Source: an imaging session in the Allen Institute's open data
# Inhibitory neurons in visual cortex hold on to a motionless picture

A picture that stops changing is expected to fade from the visual cortex. Inhibitory neurons, which pool input from many neighbours, are expected to care little about its details. The inhibitory cells of this mouse did something else. While the animal sat in front of motionless stripes, their average activity climbed for more than ten seconds, and two thirds of them distinguished between gratings of the same orientation. When the picture finally changed, they gave a brief burst and then became quieter than before.

Running supplied a second surprise. It left the cells' code for horizontal stripes intact and scrambled their code for vertical stripes, as if the animal's gaze had slid sideways.

## The cells and the experiment

Inhibitory neurons set how strongly and for how long the cortex responds. Parvalbumin cells inhibit the cell bodies of excitatory neurons, and somatostatin cells inhibit their dendrites. VIP cells mainly inhibit other inhibitory cells, and neurogliaform cells spread a slow inhibition, notably in layer 1. In this five-month-old female mouse, inhibitory neurons of all classes were targeted with the calcium indicator jGCaMP8s. The recording does not say which cell belongs to which class.

The Allen Institute imaged a column of primary visual cortex 400 µm wide for an hour, at eight depths from 49 to 322 µm and about 11 times a second. The 635 cell bodies with a usable signal are described here. Activity is the percentage rise in fluorescence above baseline (ΔF/F), and differences are given in percentage points.

The mouse was at the first stage of learning to lick when a picture changes. In this stage, a static grating fills the screen and occasionally turns by 90 degrees (Garrett et al., 2020). It turned 354 times, typically after 8.4 seconds, with no blank in between. There were four gratings, in two pairs half a turn apart, which I call horizontal A and B and vertical A and B. I take the members of a pair to have the same stripes with the light and dark bars in different places, a difference in spatial phase. That reading, and which pair is horizontal, rest on the usual convention for this task.

The mouse was hardly performing. It earned only 4 rewards, with another 34 given free. It ran for 16% of the hour, in the first 13 minutes and a few later spells, and did nearly all its licking while running. Otherwise it sat still. This is therefore a picture of inhibition in a largely disengaged animal. Unless running is mentioned, the results come from 259 changes during which the mouse neither ran nor licked.

## A change lowers inhibitory activity, and sameness rebuilds it

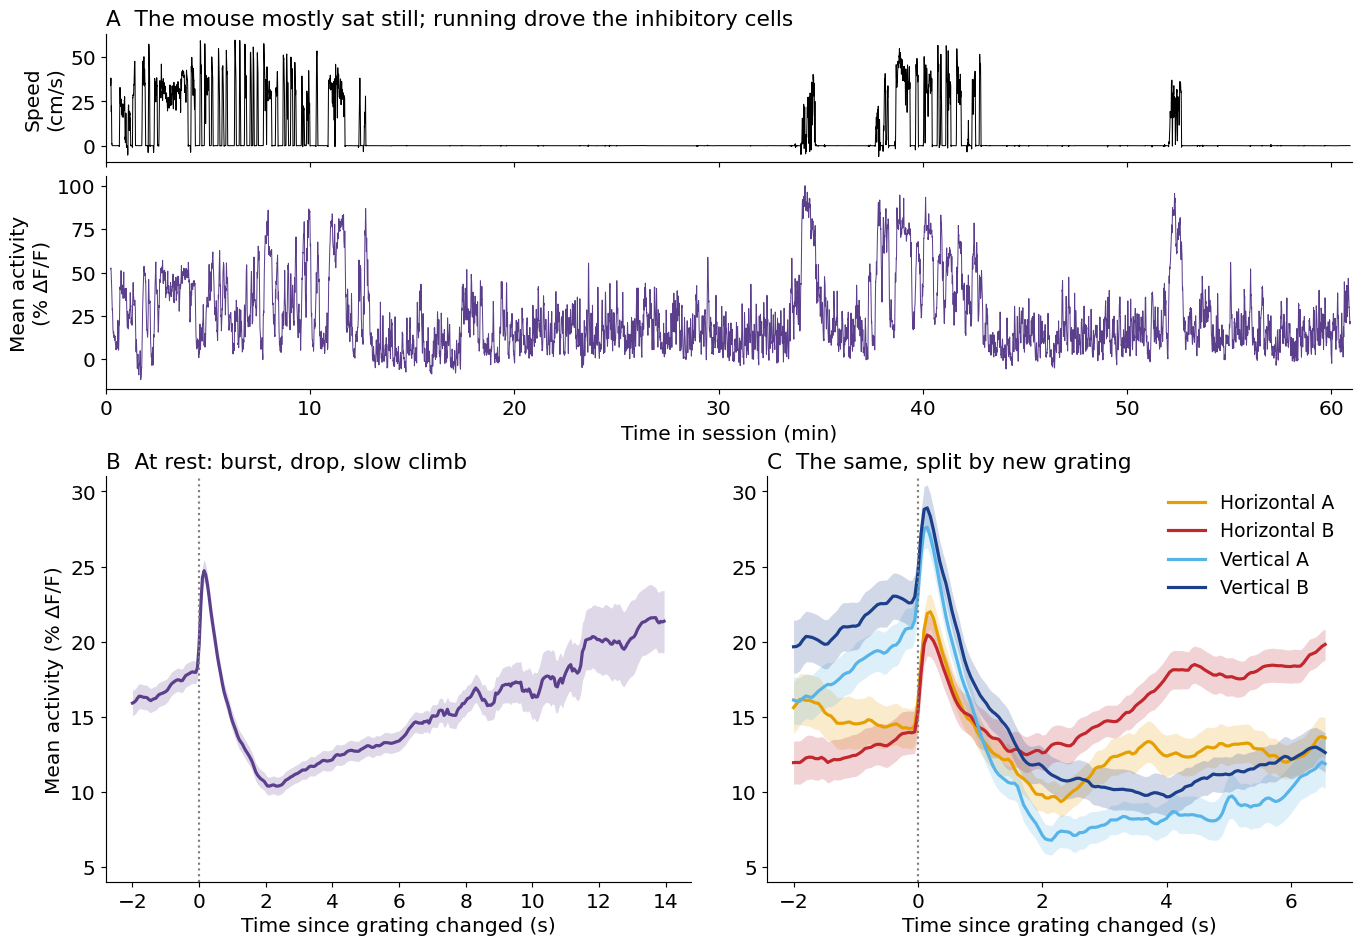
Each change first excited the population. The burst reached half its height within 50 to 70 milliseconds at every depth, averaged 6 points, and was reliable in 72% of cells. Then activity fell below its starting level. Two seconds after the change it stood at 10.9%, against 17.4% just before (panel B; shading shows the standard error). This drop was reliable in 509 cells, or 80%, and only 28 cells went the other way. At randomly chosen moments the same comparison generally gave less than 2 points.

From the trough, activity climbed by about 0.9 points per second. During the 36 gratings that stayed on for at least 13 seconds with the mouse at rest, it rose from 10.9% to 19.8%. The result was a sawtooth in which average inhibitory activity tracked the age of the picture, although larger spontaneous swings hid it in single presentations.

The climb occurred under all four gratings, but the drop depended on the transition (panel C). Horizontal stripes, especially B, sustained more activity than vertical ones, so a turn to vertical cost about 11 points. A turn to horizontal A cost 4, and a turn to horizontal B almost nothing.

Widening blood vessels can dim fluorescence on this timescale, but a shadow should dim a cell by the same proportion whether it is active or quiet. Here the cells' lowest fluorescence levels fell by 1.4% and their highest by 5.9%, so most of the drop is probably neural. Free water, which accompanied 21 of these changes and drew no licks, made no detectable difference.

In trained mice, VIP cells ramp up between familiar images and are suppressed when the next appears (Garrett et al., 2020). The sawtooth resembles that pattern stretched over many seconds, in an animal that was not using the changes to get water. It need not reflect expectation. A simpler guess is that a fresh, strong pattern recruits a suppression that wears off as its input adapts. A slow swing in arousal could also contribute.

## The cells report where the stripes lie, for as long as they stay

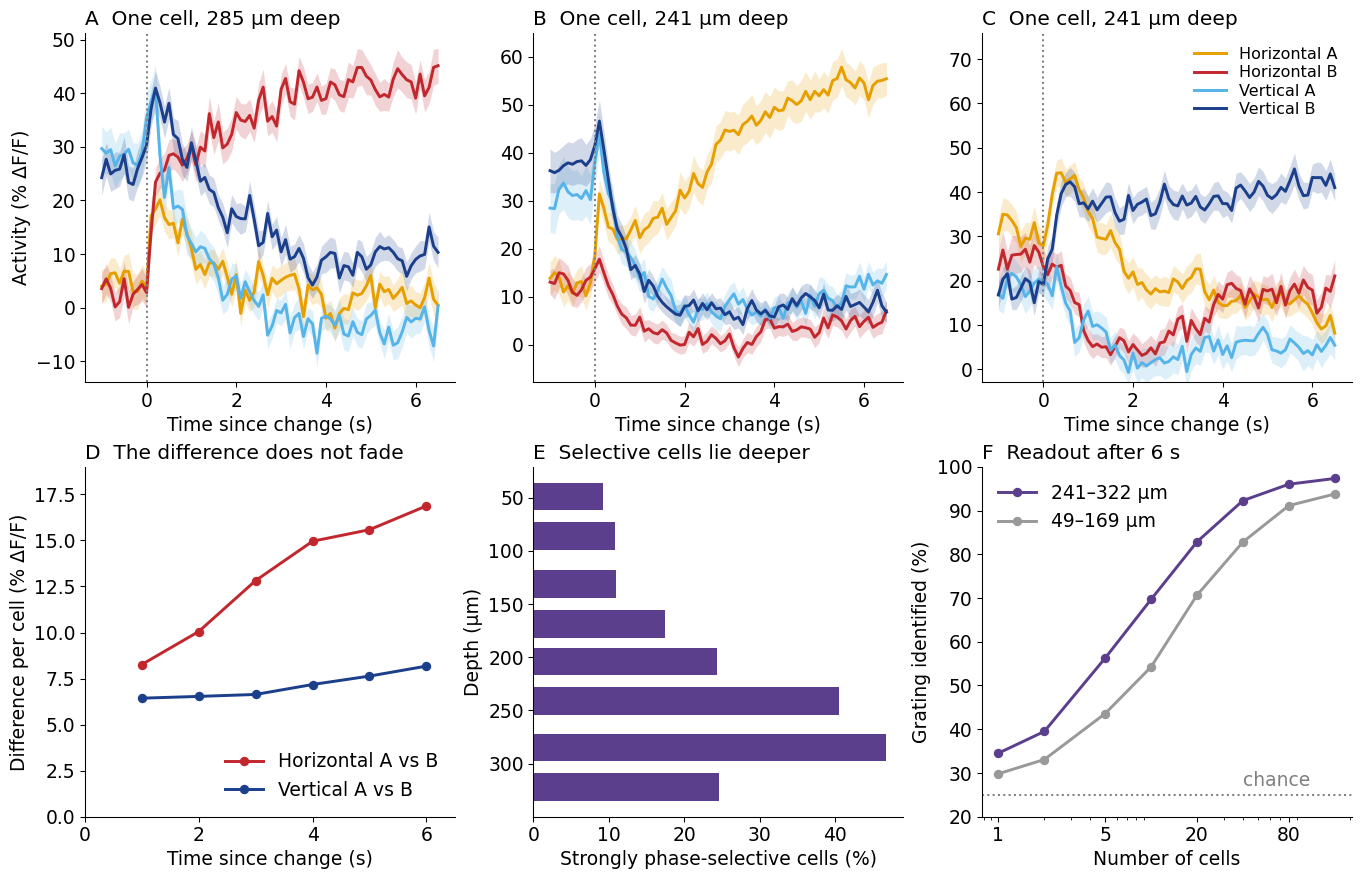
Beneath the shared sawtooth, individual cells had preferences of their own. Panels A to C show three of the clearest. Each settled at a high level for one grating and a low level for its partner of the same orientation.

Between 3 and 6.5 seconds after a change, 366 cells (58%) distinguished the two horizontal gratings and 167 (26%) distinguished the two vertical ones. In all, 421 cells (66%) were sensitive to phase. A comparable share, half to two thirds, distinguished horizontal from vertical, most of them favouring horizontal. In 145 cells the phase preference was strong, meaning that the difference within a pair exceeded the trial-to-trial standard deviation. The 130 cells with a strong preference within the horizontal pair averaged 33% for their preferred grating and 6% for its partner.

The signal did not fade. The difference between the horizontal gratings, taken as a root mean square across all cells, doubled from 8 points at one second to 17 at six seconds (panel D). The vertical difference held at 6 to 8 points. Some of that growth is probably calcium accumulating, because estimated firing differed most at onset and then held a lower, roughly steady difference. The persistence is the firm result. Twelve seconds into a grating, the population still identified which of the four was showing in 35 of 36 cases.

These preferences belonged to the cells and were stable. Horizontal preferences correlated at 0.81 between the earlier and later trials. They also survived in a similar number of cells, 349, after discounting the glow of the surrounding axons and dendrites.

The likely source is the layout of each cell's receptive field. A cell fed unevenly by light-driven and dark-driven inputs will stay active while a bar of the right brightness covers the right spot. Parvalbumin cells are known to be broadly tuned for orientation, yet neighbours differ, and each is most strongly connected with excitatory cells that share its preferences (Znamenskiy et al., 2024). Such selective wiring could preserve phase information that indiscriminate pooling would average away.

## The picture is held most firmly in the deeper cells

Strong phase preferences were found in 12% of cells between 49 and 169 µm, and in 38% between 241 and 322 µm (panel E). They peaked at 47% at 285 µm, around the bottom of layer 2/3, and fell to 25% in the deepest plane. Better imaging does not explain this, since the deep cells had noisier signals and the gap remained among cells of similar signal quality. Closeness to the thalamic input in layer 4 is a plausible cause, as is a different mix of cell classes.

Modest groups were enough to read the screen (panel F). From one second of activity, six seconds after the change, 20 randomly chosen deep cells identified the grating on 83% of held-out trials, where chance is 25%. Twenty superficial cells reached 71%, and all cells together 97%. The population's average level alone gave only 35%, so the information lay mainly in which cells were active.

Across the cortical surface, the cell bodies were almost unordered. Cells within 50 µm of one another shared a horizontal preference 58% of the time, and cells over 200 µm apart did so 57% of the time. The mesh of inhibitory axons and dendrites around them behaved differently. A smooth gradient across the field explained 42% of the variation in its preference between the horizontal gratings, against 3% for the cell bodies. For the vertical pair it explained only 8% in the mesh. The gradient may be the outline of the stripes on the cortical map of visual space, emerging only when many cells' processes are averaged. The small patch of visual space sampled here may also be why horizontal B won over A by 252 cells to 114.

## Running preserves one code and upsets the other

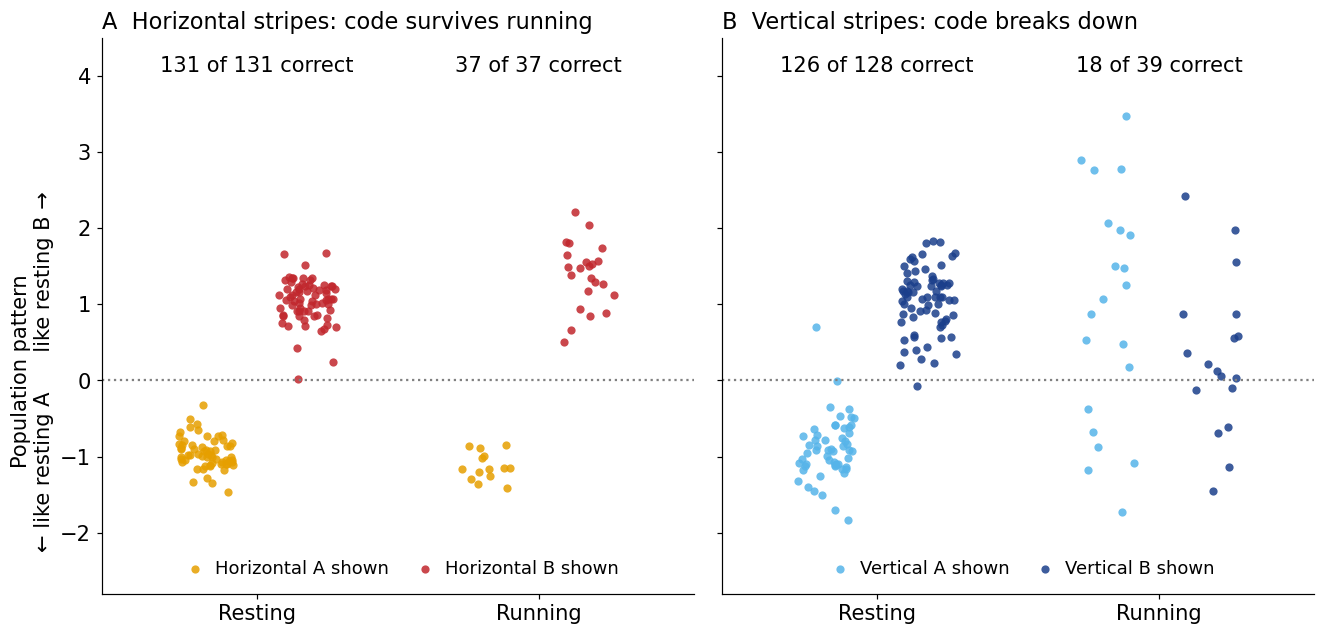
Running raised mean activity from 15% to 56%, with or without licking, and reliably excited 90% of cells. Twenty random cells told running from rest with 94% accuracy. It also nearly doubled the burst at a change, from 6 to 11 points. Broad excitation of inhibitory classes by running is well established (Pakan et al., 2016).

Through this large rise, the horizontal code held. Each dot in the figure is one grating presentation, placed by how closely the population matched its resting pattern for A or B. The resting patterns identified the horizontal grating in all 131 resting presentations and all 37 running ones.

For vertical gratings, the resting patterns were right in 126 of 128 resting presentations but only 18 of 39 running ones, no better than chance. In the first five seconds of a run the cells tended to swap the two, with A evoking the more B-like pattern. That hint rests on 24 presentations, and over running as a whole there was no reliable reversal. Some information probably remained, since patterns taken from running itself identified the vertical grating 54 to 82% of the time, depending on which presentations were held out.

The vertical code did not fail merely because it was weaker. Forty random cells read the horizontal gratings at rest about as well as the whole population read the vertical ones, yet they were still 90% correct during running.

A general change in gain should affect both orientations alike. A sideways shift of the eye would not. It slides horizontal stripes along themselves and leaves the retinal image much the same, but it can carry a receptive field from a light vertical bar onto a dark one. Head-fixed mice do move their eyes mainly horizontally, by some 10 to 20 degrees (Meyer et al., 2020), and the bars in the published task are 12.5 degrees wide. Wandering gaze would also explain why the vertical code was weaker even at rest.

Eye position was not available, so this remains an inference. If it is right, these cells report the image on the retina, and part of what looks like a change of tuning with brain state is a change in where the animal is looking.

## Some cells mark the start of a run, while many build up slowly

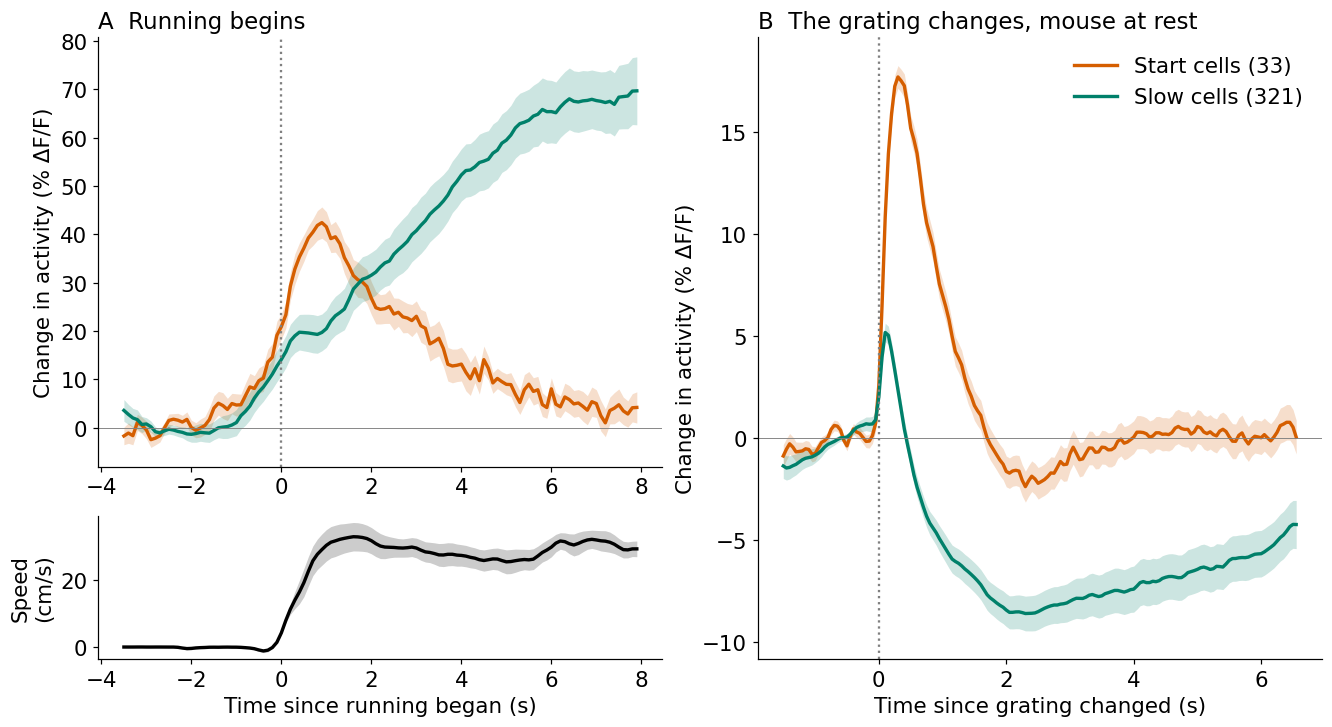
Running did not recruit the cells all at once. In 19 long bouts, the mouse reached full speed in under two seconds. A small group of 33 cells, which I call start cells, peaked at 0.9 seconds, 43 points above baseline. They then subsided although the mouse kept going, and during prolonged running they sat less than 10 points above rest. As a group they responded at all 44 starts examined.

Another 321 slow cells, half the population, needed 2.5 seconds to reach half their rise and about 8 seconds to reach its full 70 points. Part of that lag is probably calcium accumulating, since their estimated firing levelled off after about 4 seconds. They took about 3 seconds to fall halfway after a stop. The two groups are the ends of a continuum, but a cell's place on it was highly repeatable, correlating at 0.90 between alternate bouts. Slow cells made up 59% of the superficial population and 38% of the deep one. Start cells lay at a median depth of 241 µm, with none in the top plane.

The groups were defined by running alone, yet they also differed in vision (panel B). At a change of grating, start cells gave an 18-point burst, with little drop and no climb afterwards. Slow cells gave a 5-point burst, dropped by 8 points and then climbed. Start cells thus marked abrupt events of either kind, while slow cells built up during both sustained running and a sustained picture.

An obvious explanation for start cells is that the eyes move when a run begins and jolt the image. The evidence goes against the simple version of this idea. A sideways jolt should matter more with vertical stripes, yet the response was 37 points with vertical and 40 with horizontal. It was also undiminished in starts with no lick or grating change nearby.

VIP and somatostatin cells inhibit each other and prefer weak and strong visual input, respectively (Millman et al., 2020). My guess is that the start cells include somatostatin cells, which are overtaken as VIP cells and others gather a slow neuromodulatory drive. The slow group is too large to be VIP cells alone. Molecular subtype is known to predict how inhibitory cells follow brain state (Bugeon et al., 2022), so identifying these same cells afterwards would test the guess.

## The previous picture leaves a trace

Six seconds into a vertical grating, the population still revealed which horizontal grating had preceded it on 89% of held-out trials. Mismatched trial labels never exceeded 68%. The preceding vertical grating could be recovered on 75%. The trace was faint, about a sixth of the original difference for the horizontal pair.

Its form depended on depth. After a horizontal grating, superficial cells kept a weak copy of their earlier preference, with a correlation of about +0.4. Deep cells did not, and their slight lean the opposite way, about −0.1, was within the range of chance. After a vertical grating the figures were about +0.1 and −0.2.

Lingering calcium could produce the positive copy without any continued firing, so this should not be called a memory. A reversed copy, if real, would suggest adaptation, like an afterimage, in the cells that had followed the picture most strongly. In either case, the cells' calcium signals reflected two pictures at once for most of a typical presentation.

## At rest, the cells rise and fall together

The gratings and their timing accounted for only about 13% of a typical cell's variance at rest. Much of the remaining activity was graded rather than sparse. Only 9% of cells had the strongly skewed activity, with skewness above 2, that marks rare large events on a quiet background.

Between changes, the population produced surges of all sizes, and about eight a minute exceeded 10 points. A typical one of these lasted 1.7 seconds, rose by 17 points and involved a rise in 84% of cells. With the stimulus response set aside, pairs of cells correlated at 0.21 on average, and a single shared fluctuation carried 26% of the variance. The cells most involved in it tended to be those most excited by running (correlation 0.5 to 0.6).

A tiny twitch of the running wheel preceded 22% of surges and 43% of those above 25 points, against 9% of random moments. The surges may therefore be small arousals, some with a fidget, that stop short of a run. Four also occurred in the final 20 seconds, after the last grating, so they do not seem to require stripes.

Shared preferences left a smaller mark. While vertical stripes were showing, cells in different planes that both strongly favoured horizontal B correlated at 0.30, against 0.18 for two A cells and 0.20 for mixed pairs. Much of this arose because B cells followed the shared fluctuation more closely. With that set aside, like-tuned pairs of either kind still correlated about 0.05 more than mixed pairs, which fits the idea that they draw on some common inputs.

## What this circuit appears to do

In this one mouse, on one day, inhibitory activity had two components. A widely shared level rose with running, surged at rest and rebuilt slowly after each change of scene. On top of it, a cell-specific pattern, strongest in the deeper cells, kept reporting the layout of an unchanging image.

Excitatory cells were not recorded, so the consequences are a guess. Inhibition that persists and matches the current picture could hold down responses to what is already there, and its withdrawal after a change could give the new picture a few seconds of advantage. To the extent that the slow cells inhibit other inhibitory cells, the effect would run the other way. What the session does show is that the changes, and the identity of each grating, were clearly represented in cortical inhibition while the mouse was making almost no use of them.

